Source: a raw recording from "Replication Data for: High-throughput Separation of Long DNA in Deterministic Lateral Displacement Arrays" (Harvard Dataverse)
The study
The authors pump purified, stained DNA of different lengths through PDMS micropillar arrays designed to sort by size (deterministic lateral displacement), and test how pressure, DNA length and concentration affect its sideways position. There are no cells or enzymes; motion is passive transport.

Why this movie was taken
It is one recording of a series made at several pressures and lambda DNA concentrations, at the array inlet or outlet. Here phage lambda DNA (48.5 kbp, 3.7 µg/mL) is mixed with a 0.25-10 kbp DNA ladder (100 µg/mL) in 1x TE plus Pluronic, at 1000 mbar (mean speed in the gaps about 8600 µm/s), outlet region. Sample enters along one side, next to DNA-free buffer. Two panels show the same region simultaneously, not registered: left lambda DNA (YOYO-1), right ladder (YOYO-3); sides and dyes are inferred, bleed-through uncorrected. Flow is right to left (inferred). Pillars are unstained; pitch about 18 µm, gaps 2.8 µm. Widefield, 10x, 1.6 µm/pixel. 220 consecutive frames, 51.7 ms apart (exposure 50 ms), 54.28-65.61 s of a 120 s recording; flow start unknown. Moving DNA is motion-blurred and apparent pattern motion can be aliased. Contrast is fixed per panel; brightness is not comparable between panels.

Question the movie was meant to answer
Where across the array width does each DNA sample lie at the outlet at this pressure, and is that position steady?

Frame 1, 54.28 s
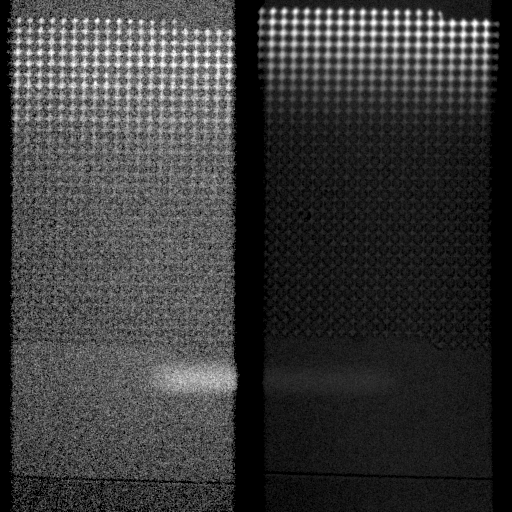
The system is purified, stained DNA carried passively by pressure-driven flow through a pillar array, with lambda DNA and a shorter ladder mixed in one sample beside DNA-free buffer. In deterministic lateral displacement, objects above a critical effective size are repeatedly bumped sideways by the pillars, while smaller ones weave through and follow the mean flow; for these gaps and this row shift the usual empirical formula puts that size near 0.6 µm [PMC7770818]. DNA has no fixed size: a relaxed 48.5 kbp coil is roughly a micrometre across, but at these speeds strong shear in the 2.8 µm gaps probably stretches it. The recording tests whether length still sets the lateral position at the outlet, and whether that position holds.

Both populations are already at the outlet and lie against the same side of the array. Lambda occupies about ten rows from that edge and then fades gradually inward; ladder is concentrated in the first six or seven and has fallen to about a tenth of its peak by the tenth. Lambda therefore reaches farther across, but overlaps the ladder broadly, so separation is partial at best. Dye bleed-through may contribute to the overlap. Single molecules pass roughly ten pillars per exposure, so the DNA appears as time-averaged fluorescence in the spaces between pillars. The faint patch outside the array may be optical and is not evidence of a displaced fraction. Steadiness cannot be judged yet.

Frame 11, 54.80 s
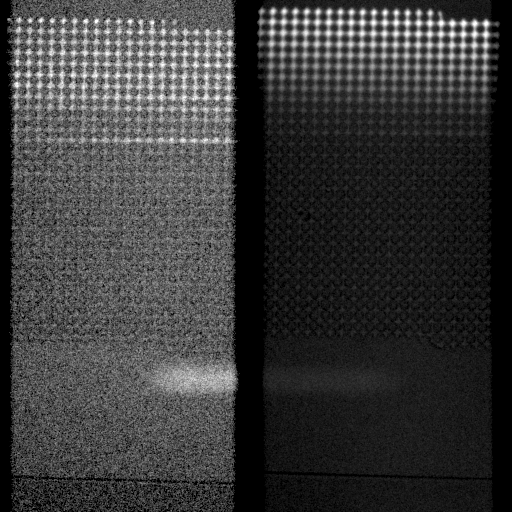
Lambda's lateral position is not steady even within half a second, whereas the ladder band barely changes. Lambda's inner rows brighten and dim from one exposure to the next; by 54.64-54.69 s it is concentrated in bright lanes, chiefly the seventh, with a sharper inner edge, and by 54.80 s it has redistributed again. Chance grouping of molecules is unlikely to do this, because 3.7 µg/mL is roughly 70 lambda molecules per 1000 µm³ and hundreds probably share each lane. Uneven delivery of long molecules could. Elastic instability of stretched coils is possible, but the waves described in other pillar arrays used about 400 µg/mL lambda, some four times the overlap concentration [PMC10893274].

In the last exposure, an unusually bright object or packet leaves a streak along the twelfth lane, beyond the main lambda band. The streak runs about 14 pillars in from the upstream edge, roughly 250 µm, which is plausible for one 50 ms exposure at this flow speed. It is probably a lambda clump or a dense group. It keeps to a single lane, but that is not yet a sign of bumping: with a row shift of 1/50, even DNA that follows the mean flow slips only one lane, toward the sample edge, about every 50 pillars. A single passage does not establish a displaced population.

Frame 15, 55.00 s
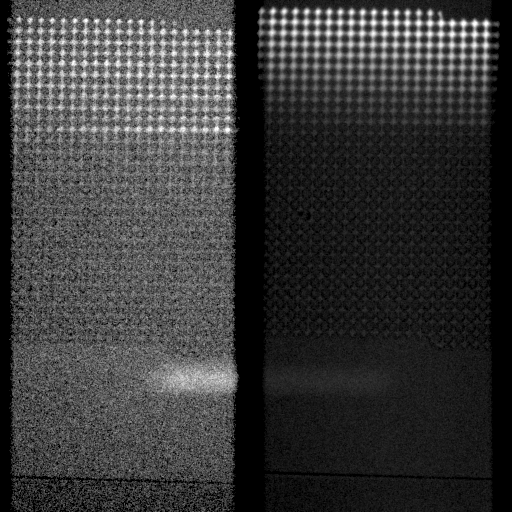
Lambda DNA is reaching the outlet partly as discrete, bright packets rather than as an even stream. The earlier streak finishes its crossing at 54.85 s, with only its downstream end left in the same lane. A second packet then enters two lanes nearer the sample edge, spans the whole view at 54.90 s and leaves by 54.95 s; a third follows by 55.00 s in the lane between those two. This order supports the inferred flow direction.

None visibly changes lane while crossing about 20 pillars. That is compatible with bumping but says little for it, because DNA following the mean flow would also stay in one lane for most stretches this short. The second packet lights the upstream end in two successive exposures, so it is probably an elongated group or train of molecules, not one compact coil. Uneven supply could send such groups, and flow along a lane would then draw them out; flow-induced concentration waves are another possibility.

The ladder keeps its profile, apart from a faint copy of each packet that bleed-through would give, which argues against the whole stream shifting sideways. Lambda's inner boundary thus fluctuates by a few rows as packets pass.

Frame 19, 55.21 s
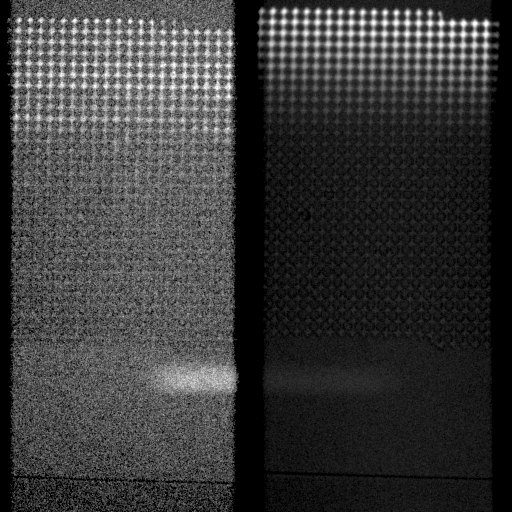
Lambda keeps arriving in bursts, and the third packet is a long train that stays mainly in one lane. It has reached most of the way downstream at 55.00 s, fills the whole view at 55.06 s, and fades from its upstream end at 55.11 s before disappearing by 55.16 s. Occupying the lane for roughly 100 ms at several millimetres per second implies hundreds of micrometres of DNA-rich fluid, far longer than one stretched lambda molecule (about 20 µm). It is therefore probably many molecules following one another. A weaker packet passes in the next lane toward the sample edge.

Afterwards lambda's inner boundary becomes softer, with faint signal between pillars farther inward. At 55.21 s signal occupies the eleventh lane upstream but is strongest in the tenth lane downstream, where it brightens toward the downstream end without having entered at the upstream end. This looks like DNA from the train slipping one lane toward the sample edge, the step that material following the mean flow must make about once every 50 pillars; a separate group cannot be excluded from one exposure. The ladder profile remains steady, so the disturbance is still largely confined to lambda.

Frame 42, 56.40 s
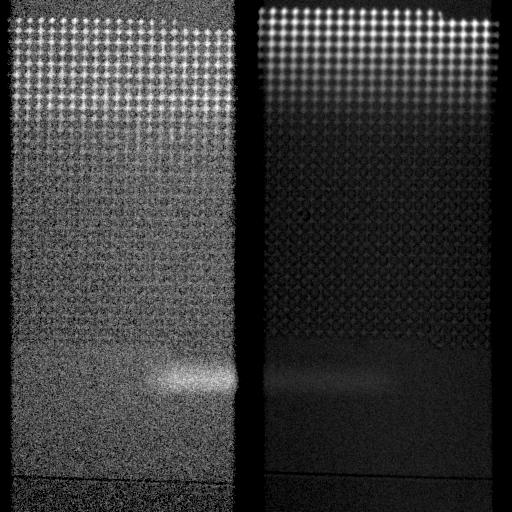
Lambda DNA keeps arriving as short-lived trains, but they come down many different lanes, so its outlet position fluctuates around a broad band rather than settling on one displaced track. A sharp packet fills about the upstream half of the tenth lane at 55.63 s, another spans the whole view around the seventh at 55.83 s, and at 56.19 s the tenth is lit upstream while a weaker trace spans the view about two rows farther in. DNA crosses the view in about 0.11 s, and these appearances are 0.2-0.4 s apart, so they are separate groups, not one packet migrating. Between 56.19 and 56.45 s the eighth lane stays bright for longer than one crossing, so supply to a lane can also be sustained.

By 56.40 s lambda's strong signal ends near the ninth row, one or two short of 55.21 s. Faint transverse links between successive pillars remain beyond it, probably molecules weaving between lanes or lingering in slow fluid there, which weakens a purely bumped reading. The ladder's bright rows hold steady; its inner tail may recede slightly, perhaps through reduced lambda bleed-through or a small shared shift.

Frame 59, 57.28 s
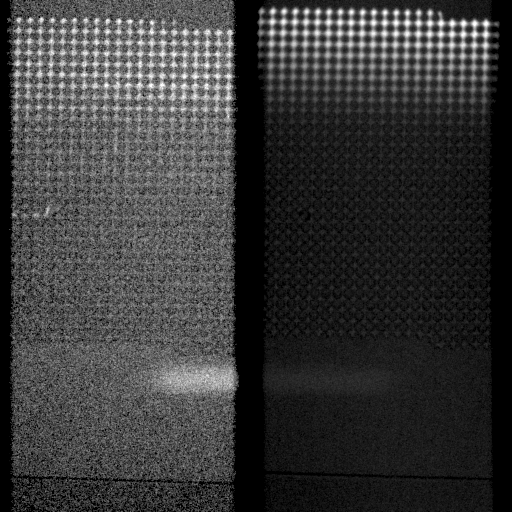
A compact, lambda-labelled object now travels far outside the main stream, near the nineteenth row from the sample edge and some eight rows beyond the inner boundary. It is seen in four successive exposures from 57.13 to 57.28 s, each time as a streak four to six pillars long that starts about where the last one ended, so it is one object moving at about 2 mm/s. That is about two-thirds of the roughly 3 mm/s expected for fluid averaged over gaps and wider spaces, perhaps because it is held back beside pillars. It carries about as much dye as lambda in two pillar cells of the main band, probably far more than one molecule. The ladder shows no clear counterpart, so this is probably a large lambda clump that was bumped farther than the rest.

At one pillar near the downstream end the track kinks briefly toward the sample edge, at the end of one exposure and the start of the next. The object is in the same lane before and after, so it did not change lane; part of it may have caught on that pillar or swung into the space beside it.

Lambda's main band meanwhile reaches rows ten to eleven by 56.87 s, then retreats, with its brightest rows near the seventh at 57.28 s. The ladder stays steady.

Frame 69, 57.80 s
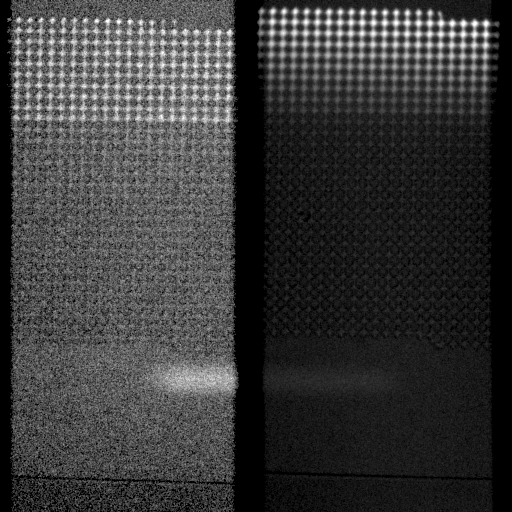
Lambda DNA reorganises from a soft-edged distribution into a broad band that stops abruptly at the tenth row, so its outlet position is still unsteady. A train lights the upstream part of the seventh lane at 57.38 s and the downstream part at 57.44 s, then fades. The tenth lane next brightens clearly at its upstream end by 57.69 s, over the upstream half by 57.75 s, and across the whole view at 57.80 s. A crossing in about 0.1 s matches free carriage at roughly 3 mm/s, so this is probably a single train filling the lane.

The tenth lane has carried earlier trains, but so have the eleventh and twelfth, so it is one recurrent inner edge among several. Signal beyond it weakens, and the far-out object leaves without a visible successor.

The ladder stays fixed, so a shift of the whole stream is unlikely. What gathers lambda into trains is not visible here: uneven supply, clumping and elastic flow fluctuations all remain possible.

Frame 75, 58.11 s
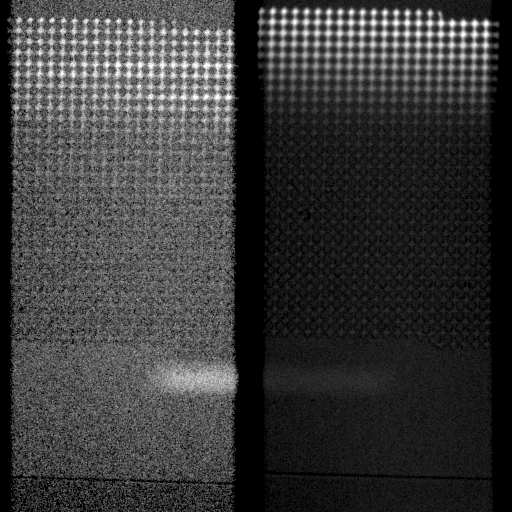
Lambda loses its abrupt boundary at the tenth row and spreads into a softer-edged distribution, so the sharp band was only a transient state. The softening enters from upstream: at 57.85 s faint lambda signal already lies beyond the old boundary there, while the downstream half keeps its step, and by 57.90 s the boundary has loosened across most of the view. The DNA pattern is therefore probably carried in from farther up the array rather than created here.

As the tenth lane empties, the ninth becomes prominent at 57.90-57.95 s, brightest toward its downstream end, with a dim eighth lane beside it. This is where DNA from the tenth-lane train should appear if some of it slips one lane toward the sample edge with the mean flow. Lambda then concentrates around rows five to seven through 58.06 s, and by 58.11 s two new trains light the upstream parts of the fifth and eighth lanes together. Faint transverse links again extend past row ten, probably DNA weaving between lanes.

The ladder's main rows hold steady, but its weak inner tail also appears to lose a step near row ten: bleed-through, or some ladder carried with lambda, could explain this.

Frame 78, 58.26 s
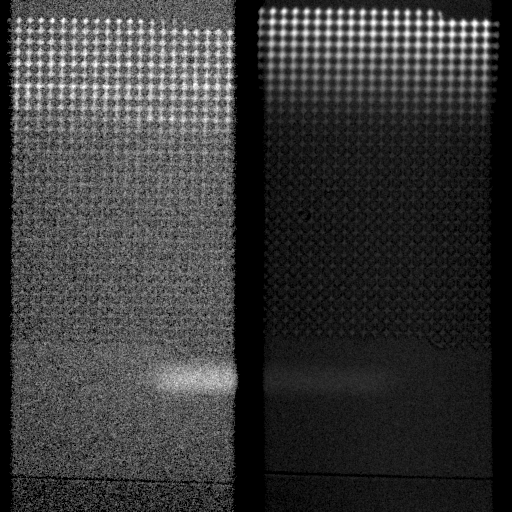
Lambda DNA sends two trains down the array side by side, deep in the band, and then reoccupies the tenth lane. The strongest is in the fifth lane: loaded upstream at 58.11 s, it fills the view at 58.16 s, is brightest downstream at 58.21 s and is leaving by 58.26 s. The eighth-lane train runs in step with it, reaching mid-view at 58.16 s and the downstream part by 58.21 s. Bunching therefore affects lanes well inside the stream as well as its inner edge, and both trains move at about 3 mm/s, as fluid averaged over gaps and wider spaces should.

By 58.26 s the seventh lane is bright, most strongly near its downstream end, and new lambda signal enters the upstream part of the tenth. The seventh-lane signal could partly be DNA slipping out of the eighth lane toward the sample edge; the tenth-lane signal arrives from upstream and is a new group. Faint links farther inward are clearest at 58.21 s.

The ladder's main rows do not change, apart from a faint copy of the trains, so lambda's fluctuations still do not look like movement of the whole stream.

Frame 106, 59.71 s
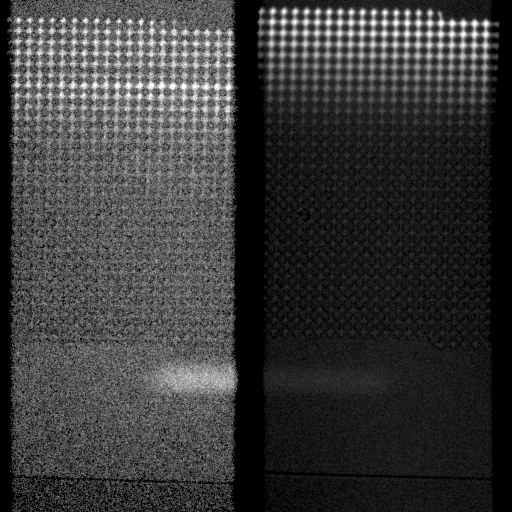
Lambda DNA keeps switching between an abruptly bounded band and one with a long, weak inner tail, while its brightest lanes recur around the seventh and eighth. The sharp edge lies at the eleventh row by 58.52 s. At 58.73 s the seventh lane is strong across the view and the edge has softened. At 58.99 s the eighth lane is bright downstream, and the band reaches roughly two rows farther inward upstream than downstream, consistent with a distribution carried in from farther up the array. A milder step at the tenth row returns at 59.25-59.45 s. By 59.71 s the seventh lane is strongest over the upstream half, with the eighth bright beside it, while faint transverse links extend to about row sixteen upstream.

The inner edge therefore has no fixed row. Concentration in some lanes while others spread means that lambda is not shifting as one body; variable supply to each lane, together with DNA passing between lanes, would do this, and elastic fluctuations of stretched DNA are a further possibility that the movie cannot test. The ladder's main rows stay steady.

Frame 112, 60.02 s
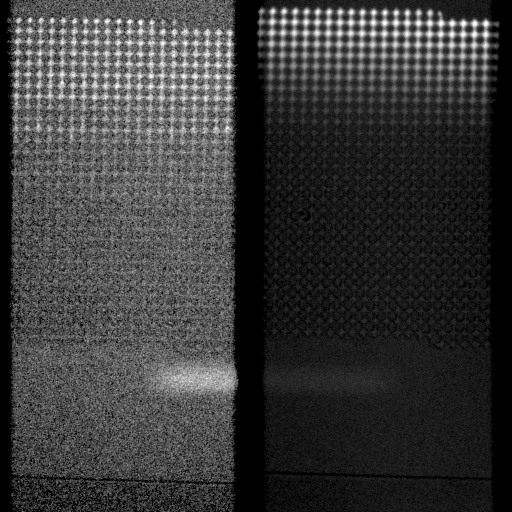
Lambda DNA is splitting into separately loaded lanes instead of spreading inward smoothly. As the seventh- and eighth-lane brightening fades, a train lights the upstream part of the ninth lane at 59.76 s, spans the view at 59.82 s and survives only near the downstream end by 59.92 s. By then lambda has entered the upstream half of both the eleventh and twelfth lanes. At 60.02 s the eleventh is lit across the view, the twelfth has faded, and lanes nine and ten are dimmer than both the eleventh and the eighth.

No group is seen crossing from the ninth lane to the eleventh, and both patterns enter from upstream, so the inward step was probably set farther up the array. The twelfth-lane signal may have left downstream or slipped into the eleventh. A dim gap between two occupied lanes is hard to explain by diffusion alone; uneven loading of lanes fits better. DNA-rich flows in other pillar arrays gather into concentration waves through elasticity, but at about 400 µg/mL lambda [PMC10893274], a hundred times this sample, so the comparison is loose.

The ladder's main rows stay steady, so lambda's inner edge moves without a shift of the whole sample stream.

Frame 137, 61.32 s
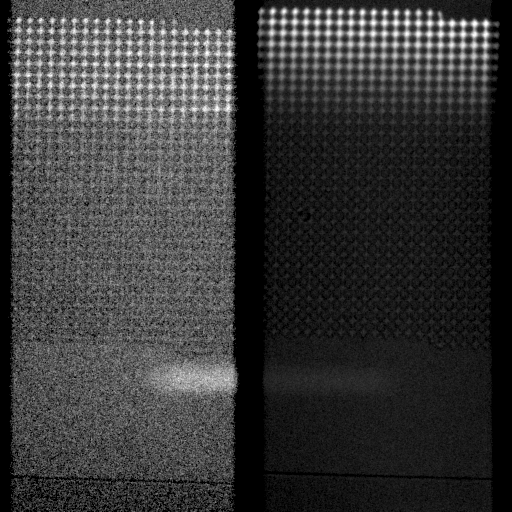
Lambda DNA withdraws its separately loaded inner lane and gathers into a narrower band, so the split at the eleventh row was transient. By 60.23 s the eighth lane is bright while the eleventh has faded; the eleventh reloads weakly from upstream at 60.39 s, by 60.44 s signal is spread over several lanes, and at 60.70 s the band is soft-edged with its strongest row near the fifth. Lambda then reloads from upstream: the eighth lane is lit over its upstream half at 60.90 s, the seventh leads at 61.11 s, a train lights the upstream half of the tenth at 61.16 s, and by 61.32 s a new train fills the upstream part of the ninth, beyond which signal drops steeply.

The edge now lies about one and a half rows nearer the sample side than at 60.02 s, so lambda fluctuates about a broad position with no sustained inward drift. Each lane is evidently fed in pulses; what spaces them lies upstream, out of view.

A compact spot near row fifteen at 61.11 s may be a clump slowed at a pillar, but one exposure cannot establish this. The ladder's main rows stay steady.

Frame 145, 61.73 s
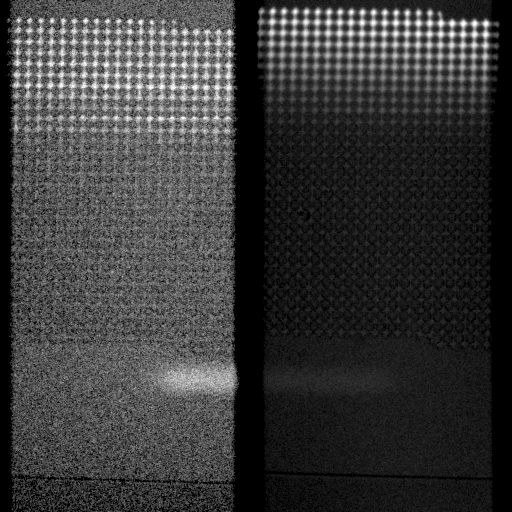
Lambda DNA swings back inward, regaining the rows it had just given up and splitting again into separately loaded lanes. The ninth-lane train spans most of the view at 61.37 s and is gone by 61.47 s, leaving a soft-edged band. By 61.52 s that band reaches the eleventh row, where a step persists. The seventh lane then brightens, and at 61.68 s a new train appears in the last few gaps at the upstream end of the tenth lane. One exposure later it has run along most of the view, while the ninth lane stays dim beside it.

That front advances at about 4-5 mm/s, faster than the roughly 3 mm/s average for fluid here and slower than the 8600 µm/s in the gaps. The leading DNA probably rides the fast streamlines away from the pillars, so this train is not held up by them. It arrives already in its lane, again placing the bunching upstream.

The ladder's main rows hold, but its weak tail extends about a row inward along with lambda, through bleed-through or some ladder moving with it.

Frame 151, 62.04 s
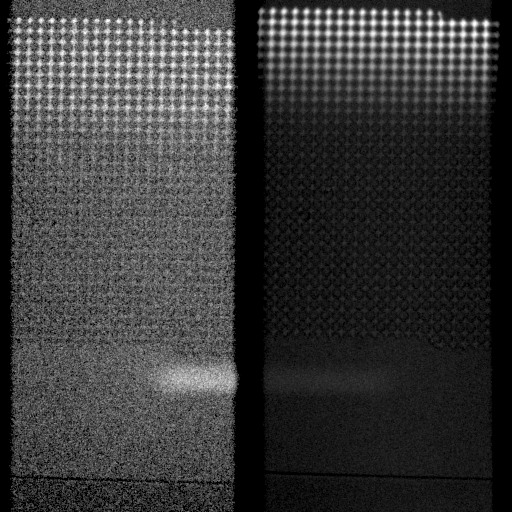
Lambda DNA empties the tenth lane and sends later groups down lanes nearer the sample edge, so its split distribution relaxes into a softer-edged band. The tenth-lane train survives mainly at the downstream end by 61.78 s; only weak, patchy signal follows by 61.83 s. A new train lights the upstream half of the eighth lane at 61.89 s and its downstream part at 61.94 s. That is roughly 3-4 mm/s, compatible with free carriage by the fluid. By 62.04 s the ninth lane brightens upstream, with faint lambda signal reaching about the twelfth row there.

The bright part of each train keeps to one lane while it crosses, as it would over 20 pillars whether bumped or following the mean flow, so the lane was probably set farther up the array. Weak links beyond the edge suggest some DNA still exchanges between lanes.

The ladder's main rows hold, but its weak tail retreats about a row as lambda's inner lane empties. This repeated covariation fits bleed-through or a little ladder carried with lambda, not movement of the whole stream.

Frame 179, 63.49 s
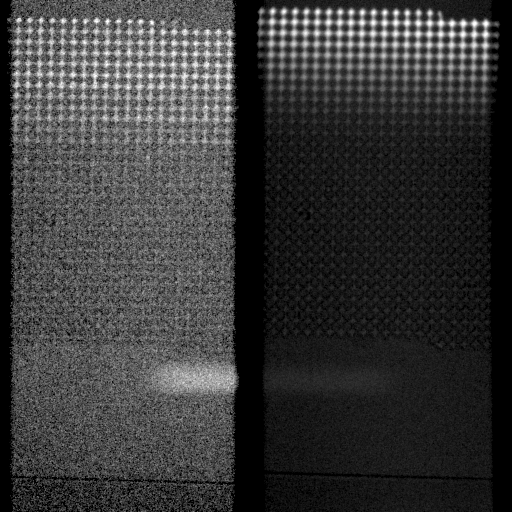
Lambda DNA edges inward again, first as a short eleventh-lane train and then as a weak outer boundary that steps at the twelfth row. The fourth lane, deep in the band, leads at 62.30 s; one exposure later a train fills the upstream half of the eleventh lane. The tenth is lit upstream at 62.40 s and strongly, especially downstream, at 62.51 s as the eleventh empties, so it probably holds a group of its own plus DNA slipping back from the eleventh. That edge softens by 62.76 s, lanes nine and ten reload by 63.02 s, and a faint limit appears at the twelfth row at 63.23 s. At 63.49 s lambda is bright out to the tenth row in the upstream half, where the weaker signal reaching the twelfth is also clearest. The extra displacement was therefore probably set farther up the array. Earlier trains and traces also reached the twelfth row, so this is a return rather than a new extreme.

Compact spots just beyond the edge, near rows thirteen to fourteen at 62.30 and 63.49 s, lack the long streaks of freely carried DNA. They are probably molecules or small clumps briefly slowed in the sheltered fluid between pillars, although noise could mimic a single spot.

The ladder's main rows stay steady, so its outlet position remains far more stable than lambda's.

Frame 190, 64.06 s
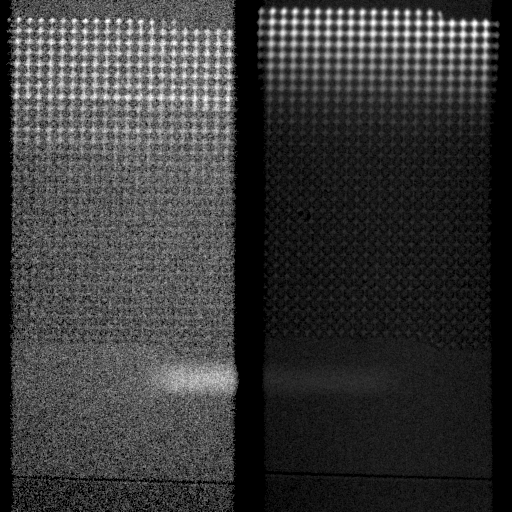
Lambda DNA again splits into separate lanes, with a farther inward surge lasting about 0.15 s. At 63.59 s a train lights most of the ninth lane while weaker signal persists as far as the twelfth. The inner group is then strongest around lanes ten and eleven, until a bright train appears in the upstream half of the twelfth at 63.95 s, with faint lambda signal around row thirteen. The twelfth lane is brightest downstream at 64.01 s; by 64.06 s it has dimmed, and the eighth and eleventh are lit across the view with weaker lanes between.

Loading of the twelfth lane from upstream supports an inward step set farther up the array. The eleventh-lane signal that follows is strongest downstream, where DNA slipping back one lane with the mean flow should appear, though a new group could also contribute. Recurrent dim gaps fit uneven loading of lanes better than smooth diffusion; whether flow or supply causes it is not visible.

The ladder's main rows do not follow this surge, so displacement of the whole sample stream is unlikely.

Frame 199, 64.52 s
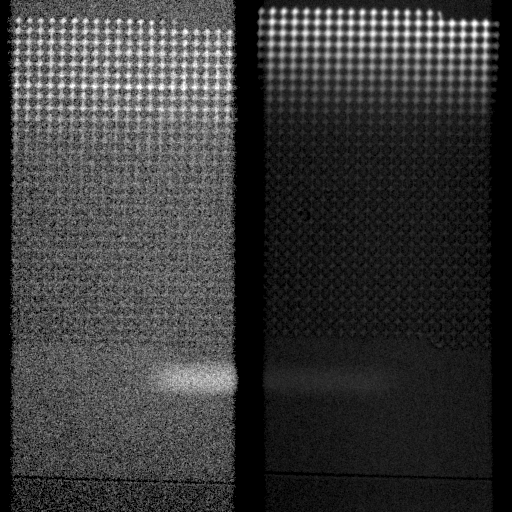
Lambda DNA loses its separate eleventh-lane strand, holds a weak inner shoulder for a few tenths of a second, then pulls back into a narrower band. The shoulder still ends near the twelfth row at 64.37-64.42 s, but by 64.52 s signal drops sharply after the tenth, leaving only faint links beyond.

Within the band, the ninth lane loads from upstream at 64.16 s and spans the view by 64.21 s, the eighth leads at 64.32-64.37 s and the tenth brightens modestly at 64.42 s, before the seventh and ninth lead across the view at 64.52 s. This out-of-order sequence argues against one group sliding steadily sideways. Successive lambda groups probably arrive already assigned to different lanes farther up the array, although some DNA may pass between lanes within the view.

The ladder's main rows hold, while its weak tail also ends more abruptly near the tenth row. That matching edge again suggests bleed-through or some ladder carried with lambda, not a shift of the whole stream.

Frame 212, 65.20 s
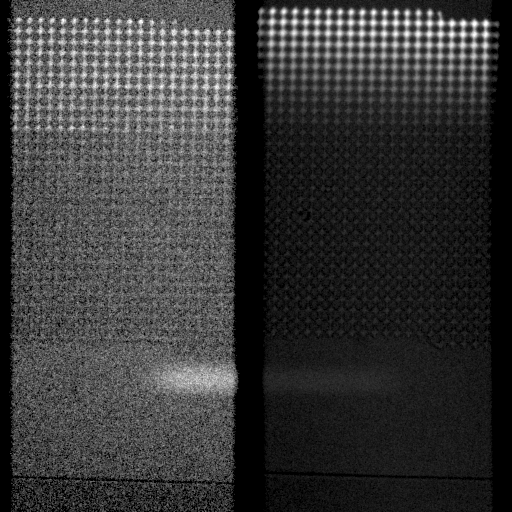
Lambda DNA contracts, then sends narrow trains back down the eleventh lane, so its inner boundary still shifts within a few tenths of a second. A weak shoulder reaches rows eleven to twelve at 64.63-64.73 s. By 64.83 s the strong band stops at the eighth row, with a fainter step near the tenth. A train then enters the upstream end of the eleventh lane at 64.94 s, fills its upstream half at 64.99 s and is downstream at 65.04 s. A second lights only the last few upstream gaps at 65.09 s, the upstream half at 65.15 s and the downstream half at 65.20 s. Each crosses at about 3 mm/s, compatible with free carriage by the fluid.

The seventh lane stays visible through most of this, so the inner trains probably add to the main stream without its moving sideways. They arrive already in lane, again pointing to bunching upstream.

The ladder's main rows stay in place, while its weak tail regains about a row, consistent with bleed-through or some ladder carried with lambda.

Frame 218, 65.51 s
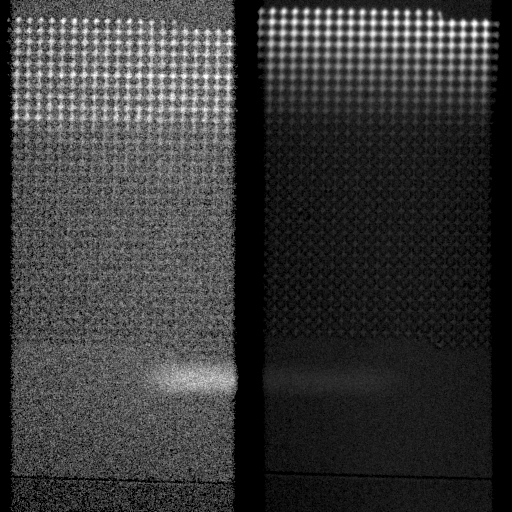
Lambda DNA gives up the eleventh lane and reloads the tenth, so its inner boundary steps back about a row. The eleventh-lane train is gone by 65.25 s, leaving a band that ends near the tenth row and softens by 65.35 s. A new train then enters the upstream part of the tenth lane at 65.40 s, runs through most of the view by 65.45 s and remains clearest at the downstream end at 65.51 s, when the sixth lane is also bright. Its front advances at roughly 3 mm/s, compatible with free carriage by the fluid.

The bright part of the train keeps to its lane, which again places the choice of lane upstream. The ladder stays in place, although its rows five to eight are now 6-8% dimmer than in the first two seconds, a small change in its inner flank rather than a shift of its edge. Over these eleven seconds, then, lambda's band has fallen to half height between about the ninth and twelfth rows without settling, overlapping a steadier ladder: lambda reaches farther, but separation stays partial and unsteady.

